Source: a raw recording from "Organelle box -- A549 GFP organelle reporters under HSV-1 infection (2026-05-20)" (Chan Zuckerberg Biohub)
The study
Live A549 human lung adenocarcinoma cells, each well carrying one of eight GFP-tagged organelle markers, are left uninfected or infected with mCherry-tagged herpes simplex virus 1 (HSV-1) at MOI 3 and imaged every 3 h on a spinning-disk confocal.

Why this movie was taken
It is one of 16 fields of the infected GOLGA2 well (B2); 9 fields of an uninfected well (A2) are the control. Nobody chose it for what it shows. Four panels of one field: top left, GFP-GOLGA2 (Golgi apparatus marker), a maximum projection that may not span the whole cell depth; top right, label-free phase, one plane; bottom left, viral mCherry, which fills infected cells, one plane; bottom right, Hoechst (DNA), one plane. Eight frames at 0, 3, 6, 9, 12, 15, 18 and 21 h after virus was added; 0.349 µm per pixel. Fluorescence is shown at fixed contrast with gamma 0.7, and the brightest parts can saturate. Bleaching, drift and focus are uncorrected. Cells can move, divide or detach unseen between frames. Fields of one well may overlap and are not independent replicates.

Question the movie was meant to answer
Do the Golgi marker, cell shape, nuclei and viral mCherry signal change over 21 h after virus addition, and if so when and in which cells?

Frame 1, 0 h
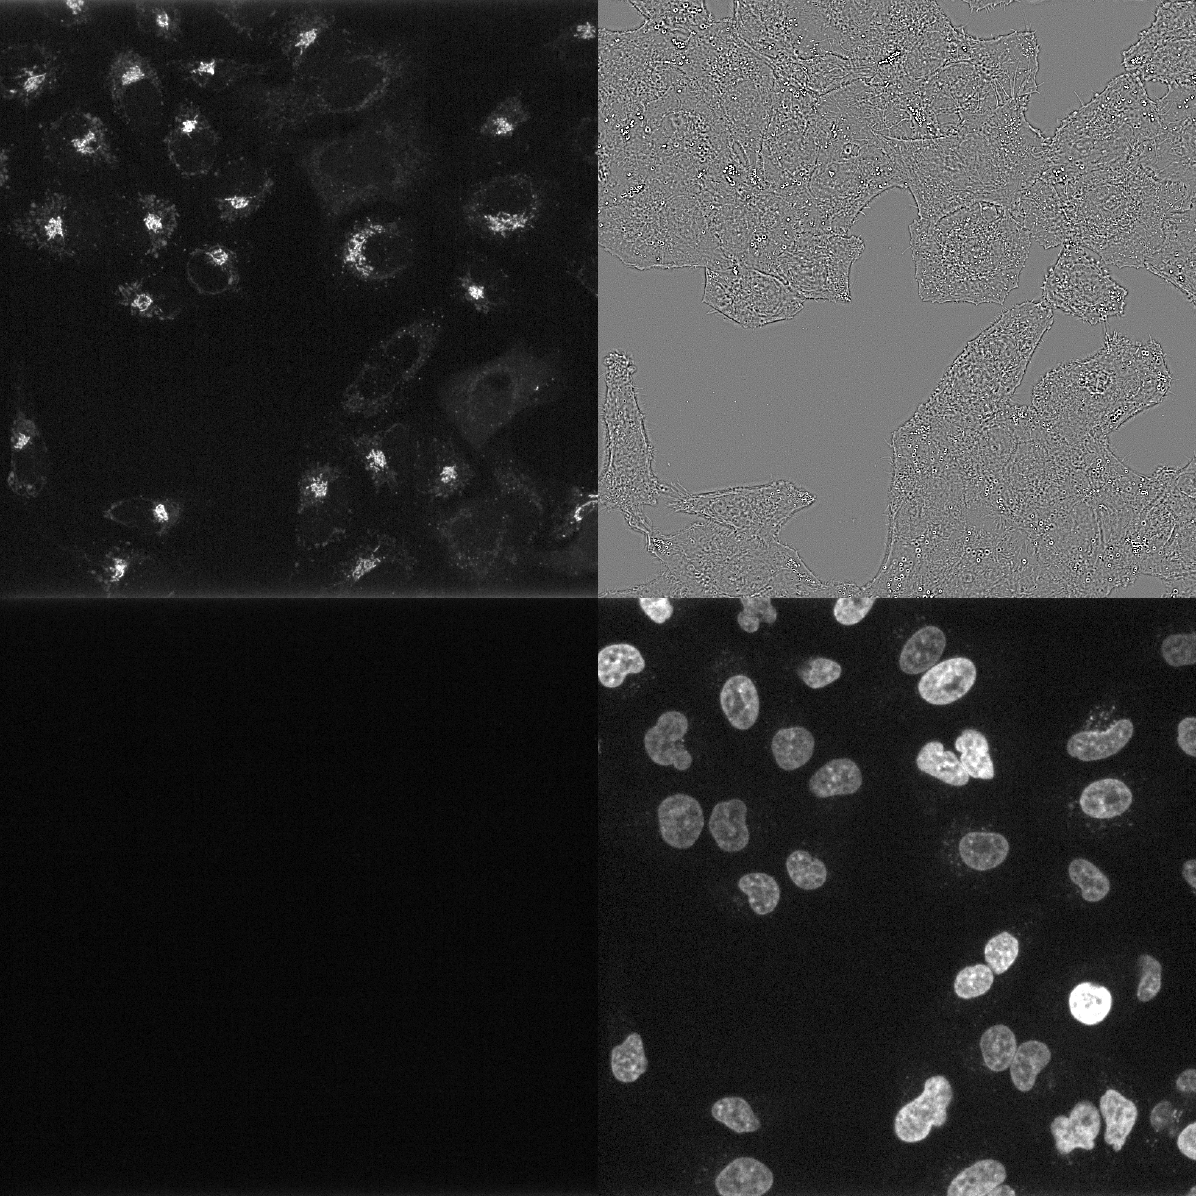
These A549 lung epithelial cells carry GFP on GOLGA2 (GM130), a matrix protein on the cytosolic face of the cis-Golgi that helps tether incoming vesicles and link stacks into a ribbon. Microtubules and dynein normally gather that ribbon beside the centrosome, where it processes secretory and membrane proteins. HSV-1 would draw on this system: in other work, its DNA enters the nucleus, is transcribed and replicated there, and its glycoproteins traffic through the Golgi before capsids gain their envelope at trans-Golgi or endosomal membranes. Golgi dispersal is known late in infection, so the experiment asks whether and when it happens here, cell by cell.

At 0 h the cells look unperturbed. Most hold a compact GOLGA2 cluster against one side of the nucleus, while a few have a crescent of Golgi elements curving around it. Others show only scattered puncta or diffuse cytoplasmic GFP, so their Golgi is poorly reported, probably through uneven marker expression. The cells are flat and spread in islands with open gaps. Nuclei are mostly oval or lobed with textured interphase chromatin; one is rounder and much brighter, in a spread cell with diffuse GFP. No cell shows mCherry, as expected before viral gene expression, so infected cells cannot yet be identified.

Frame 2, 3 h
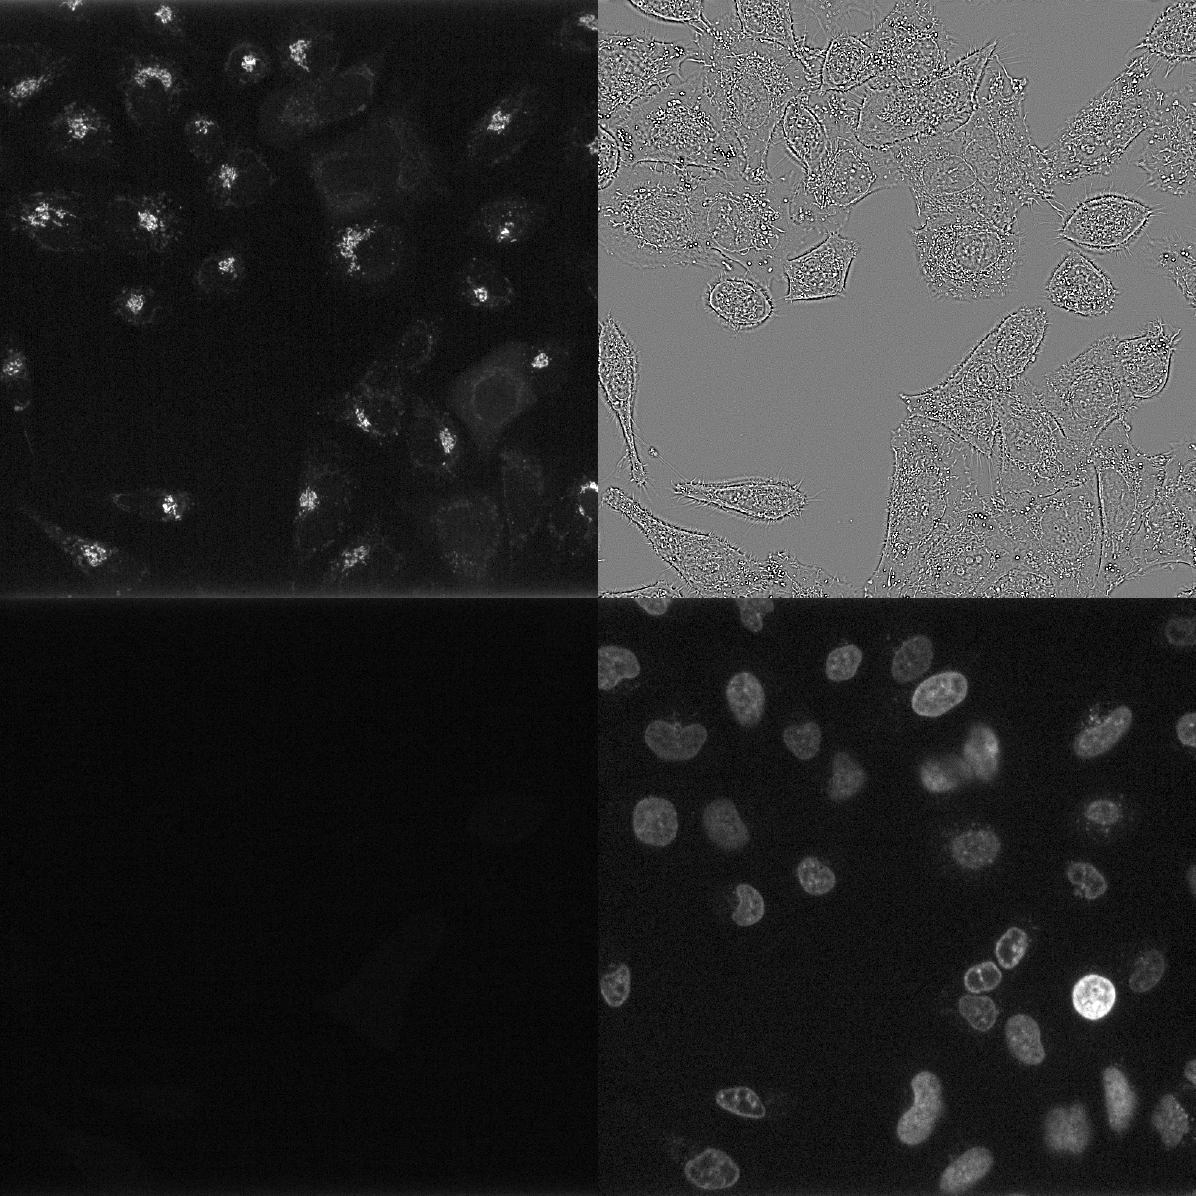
Infection is taking hold in a subset of cells: viral gene expression has begun and some nuclei are reorganizing. mCherry is just above background in a few cells, including the spindle-shaped and elongated cells at the lower left, the cell holding the tight nuclear pair, and a narrowed cell to its upper right. In the first three, Hoechst now outlines the nuclear rim and a few internal clumps around darker spaces, where chromatin was evenly textured. In other work, HSV-1 replication compartments push host chromatin outward this way, though no viral DNA or protein is labelled inside these nuclei. Hoechst also dims in cells without mCherry and, less strongly, in uninfected wells, so part of that is bleaching or dye loss, and several nuclei are out of focus.

Many cells have pulled in, opening gaps and leaving fine retraction fibres, probably as adhesion weakens. Some lack detectable mCherry. Uninfected cells keep spreading over the same interval, so exposure to virus or its inoculum is a likelier trigger than imaging. GOLGA2 remains mostly compact and juxtanuclear, even in the spindle-shaped mCherry cell. In the narrowed mCherry cell, though, the broad crescent has shrunk to a small clump with scattered spots, so dispersal may be starting there.

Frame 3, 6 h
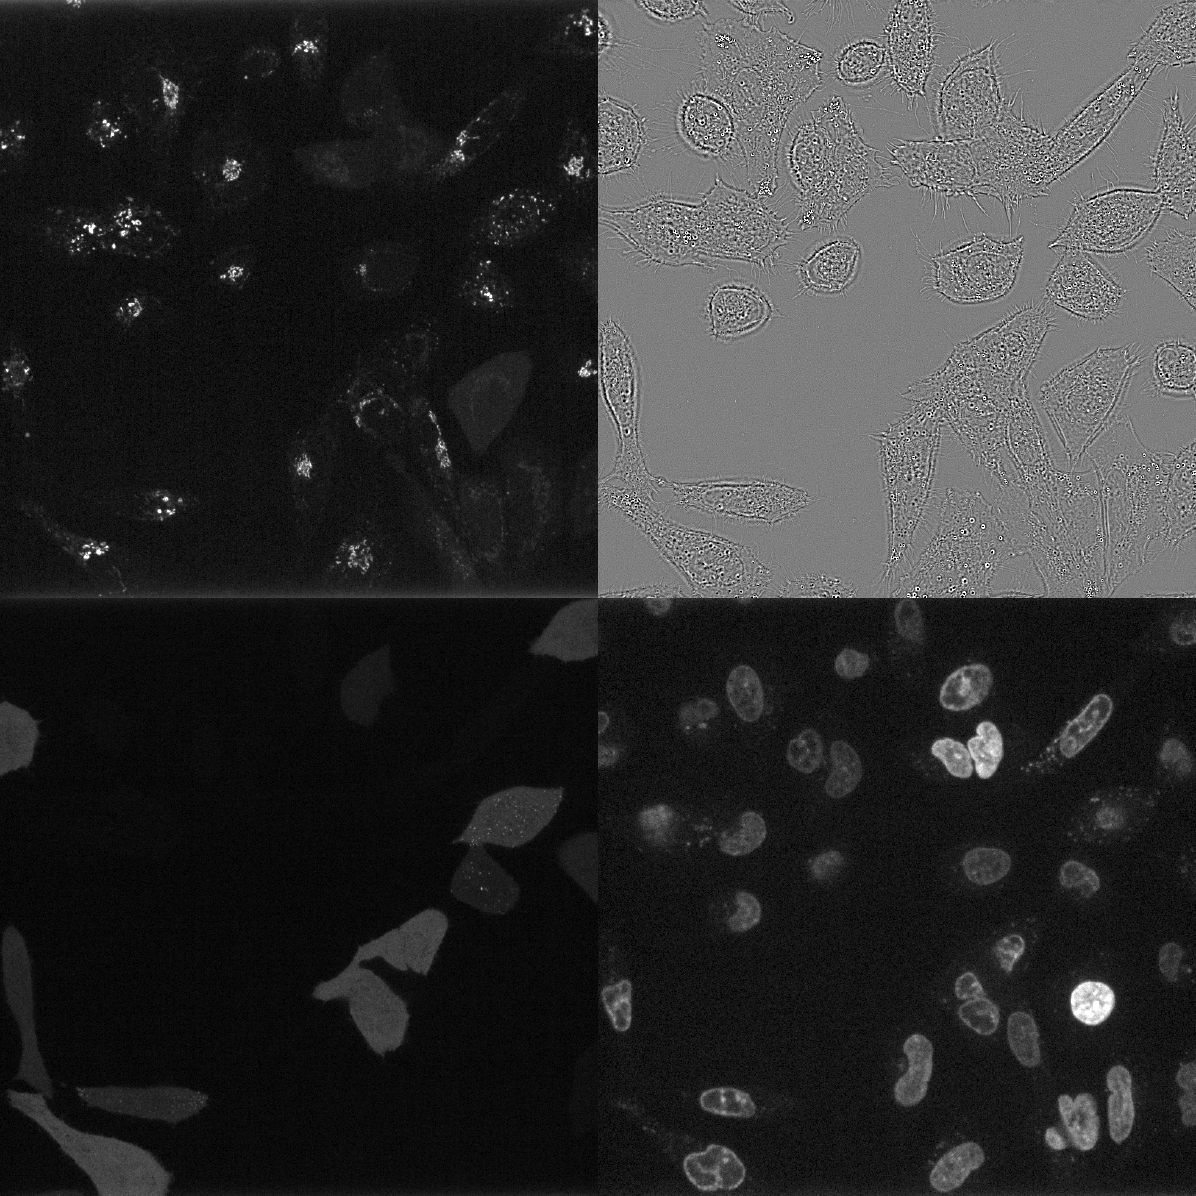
HSV-1 gene expression is now established in roughly a dozen cells, and Golgi breakup has begun in some of them. mCherry fills the two lower-left spindle-shaped cells, their elongated neighbour, the adjoining central cells and others at the edges, at unequal levels that suggest staggered or unequal infection. In the lens-shaped mCherry cell and the dimmer one beneath it, GOLGA2 is now in puncta. Similar dots in the mCherry and Hoechst channels could partly be autofluorescence. The lower spindle-shaped cell's Golgi has become a few coarse blobs, suggesting ribbon unlinking, perhaps from altered microtubules or vesicle traffic.

Infected nuclei show stronger Hoechst rims and strands around dark spaces, consistent with expanding replication compartments displacing chromatin.

The central oval cell changes most before any reporter is detectable: its large GOLGA2 crescent has almost vanished, leaving one small spot and a faint perinuclear haze, while mCherry stays at background. A pair at the left also has fragmented Golgi with mCherry at or barely above background. The upper island has broken into narrower or rounded cells, yet several rounded ones keep compact clusters. Golgi loss therefore follows neither reporter brightness nor rounding alone. Uninfected cells stay spread with compact Golgi at this time, which favours infection still below detection over ordinary culture stress.

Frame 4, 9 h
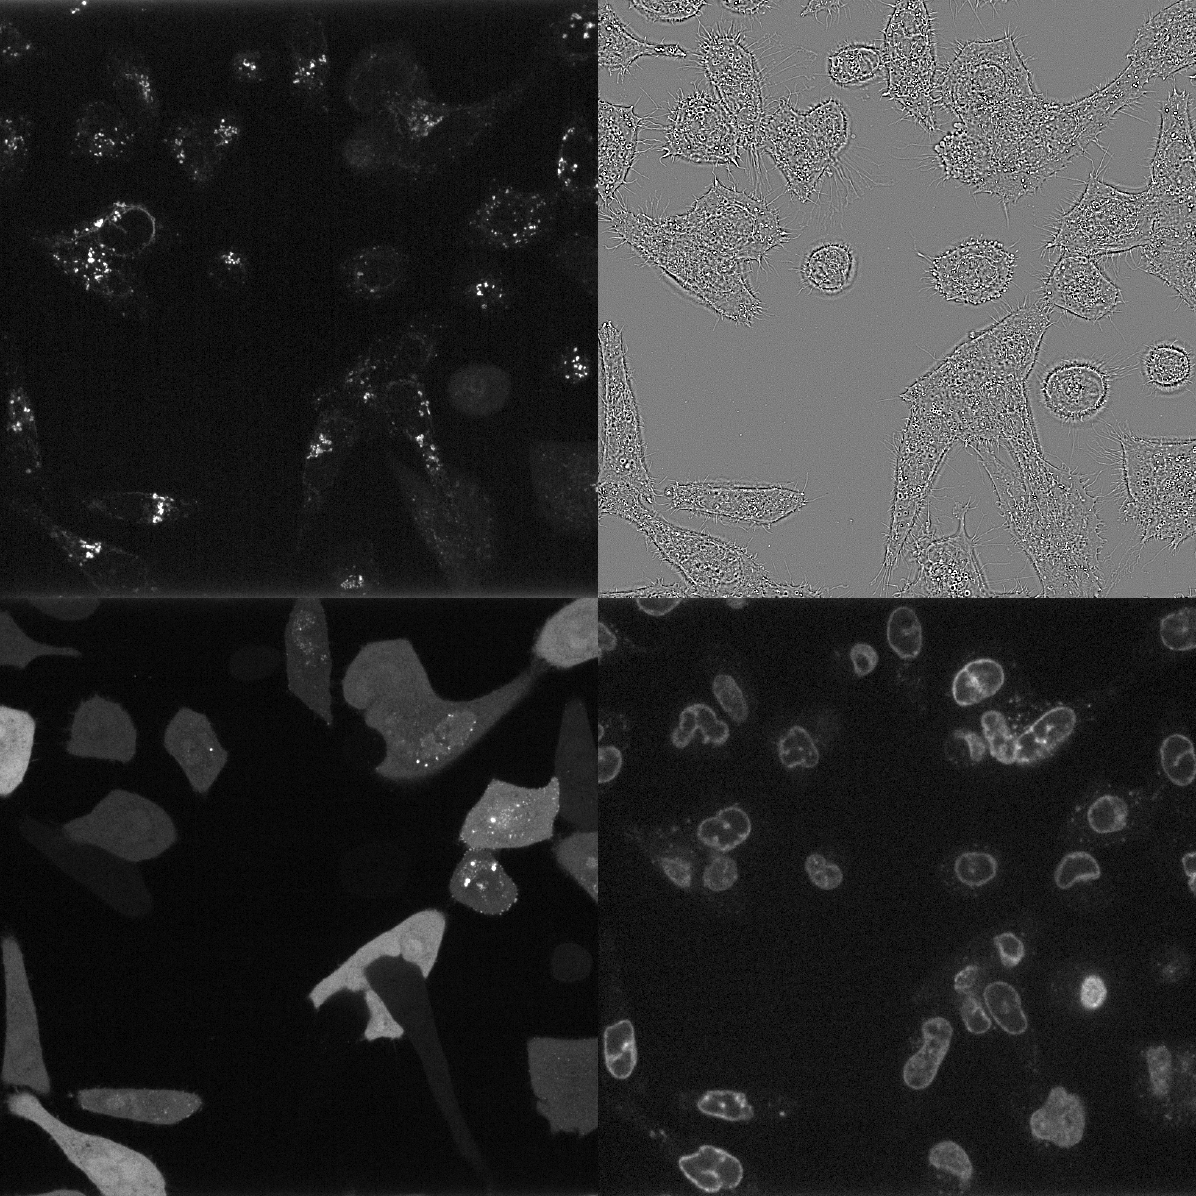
HSV-1 gene expression has spread to most cells, and about two-thirds of nuclei now show thin Hoechst rims around dim interiors, including several that were evenly stained, as expected if replication compartments push chromatin outward. The left pair, whose mCherry was at most barely detectable at 6 h, now shows it at two levels, so early infection below detection probably explains at least part of their Golgi breakup. The rounded cell below the pair has respread against it, and the dim mCherry territory spans two nuclei. The brighter cell has GOLGA2 outlining the nuclear edge, perhaps Golgi membrane pressed against the envelope.

At the upper right, three nuclei now share one continuous mCherry territory where only the upper cell was clearly positive before; a fourth lies in a small, almost mCherry-free cell against it. Viral glycoproteins may have fused these cells, though tight overlap with similar expression is possible.

The cell with the unusually bright round nucleus has rounded up, and that nucleus looks about a third smaller in this plane, with mCherry barely above background. Collapse therefore does not require strong reporter.

Golgi fragmentation has spread into the elongated left-edge and central cells, but a few small clusters persist. Some upper-left cells look more spread again, so the earlier rounding was partly reversible.

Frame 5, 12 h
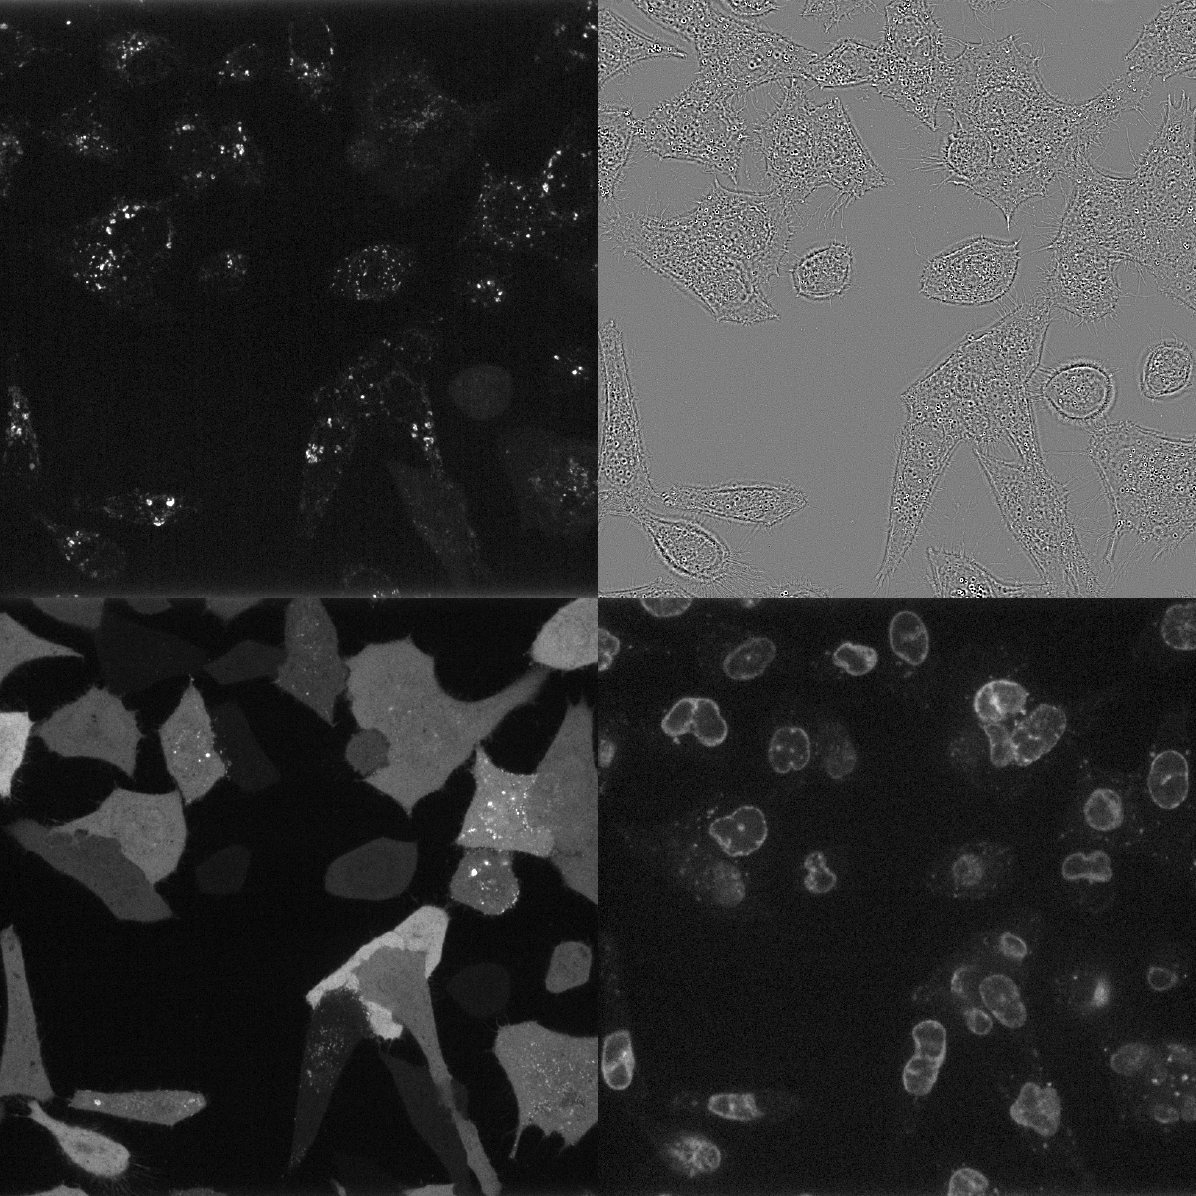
HSV-1 gene expression now reaches nearly every cell. mCherry climbs in holdouts such as the central oval cell, barely detectable before, and becomes faintly visible in small rounded cells, while the left pair and the cell with the long process brighten. Cells are progressing on staggered clocks, from delayed first infection or secondary spread.

Golgi dispersal accompanies this. The oval cell, which lost its compact Golgi before any mCherry was detectable, now shows many GOLGA2 puncta with mCherry still dim, again showing that reporter level does not set the timing. The left pair's nuclear-edge outline has largely broken up, although coarse clusters persist in the lower spindle-shaped cell.

The shared upper-right territory has lost its brighter patch and become uniform, and its three nuclei have drawn together until they touch. Both support fusion, as nuclei commonly cluster in a syncytium; the small dimmer cell against it keeps a sharp border, so it has not visibly mixed. The large lower-right cell also holds several separate nuclei in one mCherry outline.

Many upper-island cells have flattened and re-formed contacts despite rising mCherry, so earlier rounding was not terminal. By contrast, the lowest left cell has contracted into an oval body, perhaps late cytopathic change.

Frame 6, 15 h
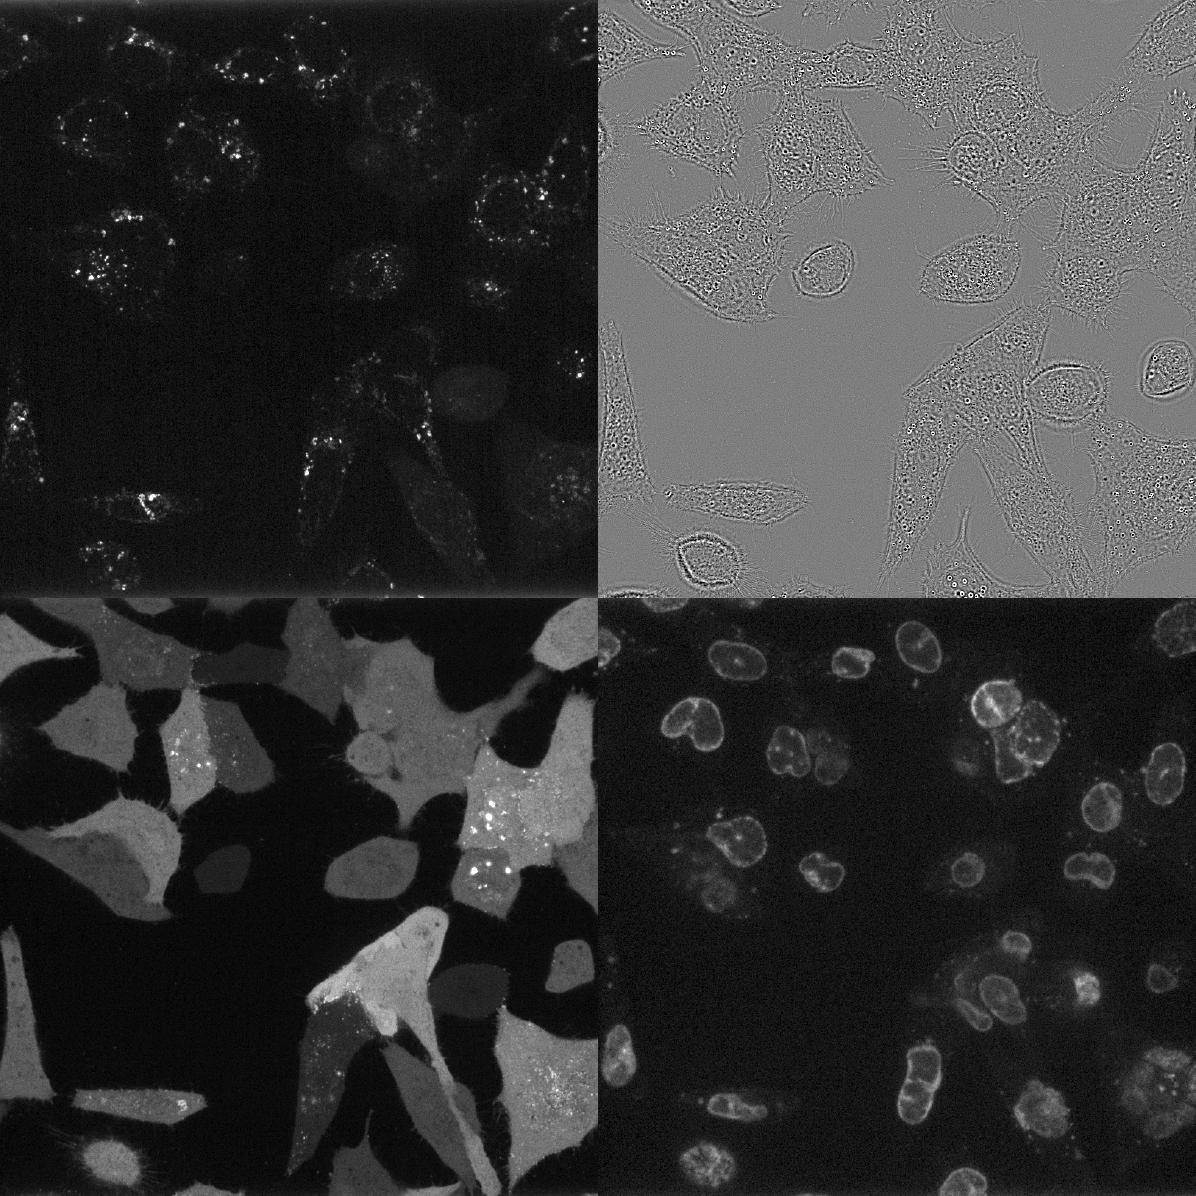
HSV-1 gene expression is catching up in the late starters, while the Golgi fragments are rearranging. mCherry rises in the oval cell, the upper-left flat cells and the cell with the long process. GOLGA2 puncta now ring the nucleus in several respread cells, so dispersed Golgi elements stay perinuclear rather than scattering evenly, perhaps partly because these cells are flatter.

Fusion is not universal. The left pair overlaps but stays sharply divided. The small cell against the shared territory now matches its mCherry, but its outline persists, so its own expression could explain the rise. The shared territory stays uniform with its nuclei in contact, as expected in a syncytium. The punctate right-hand cell and its right-edge neighbour have reached the same mCherry level and the step between them has faded; fusion or simple catching-up would both do this. In the lower-right cell the nuclei pack into a rosette.

mCherry puncta have enlarged in the right-hand pair and line some cell borders, perhaps viral assemblies or vesicles at contacts; they are not identified here. The lowest left cell has lost its process and rounded over retraction fibres, with clumped Hoechst, strengthening the late cytopathic reading. A bright left-edge cell has pulled in too, leaving a rounded rim at the field edge and fibres where it had spread.

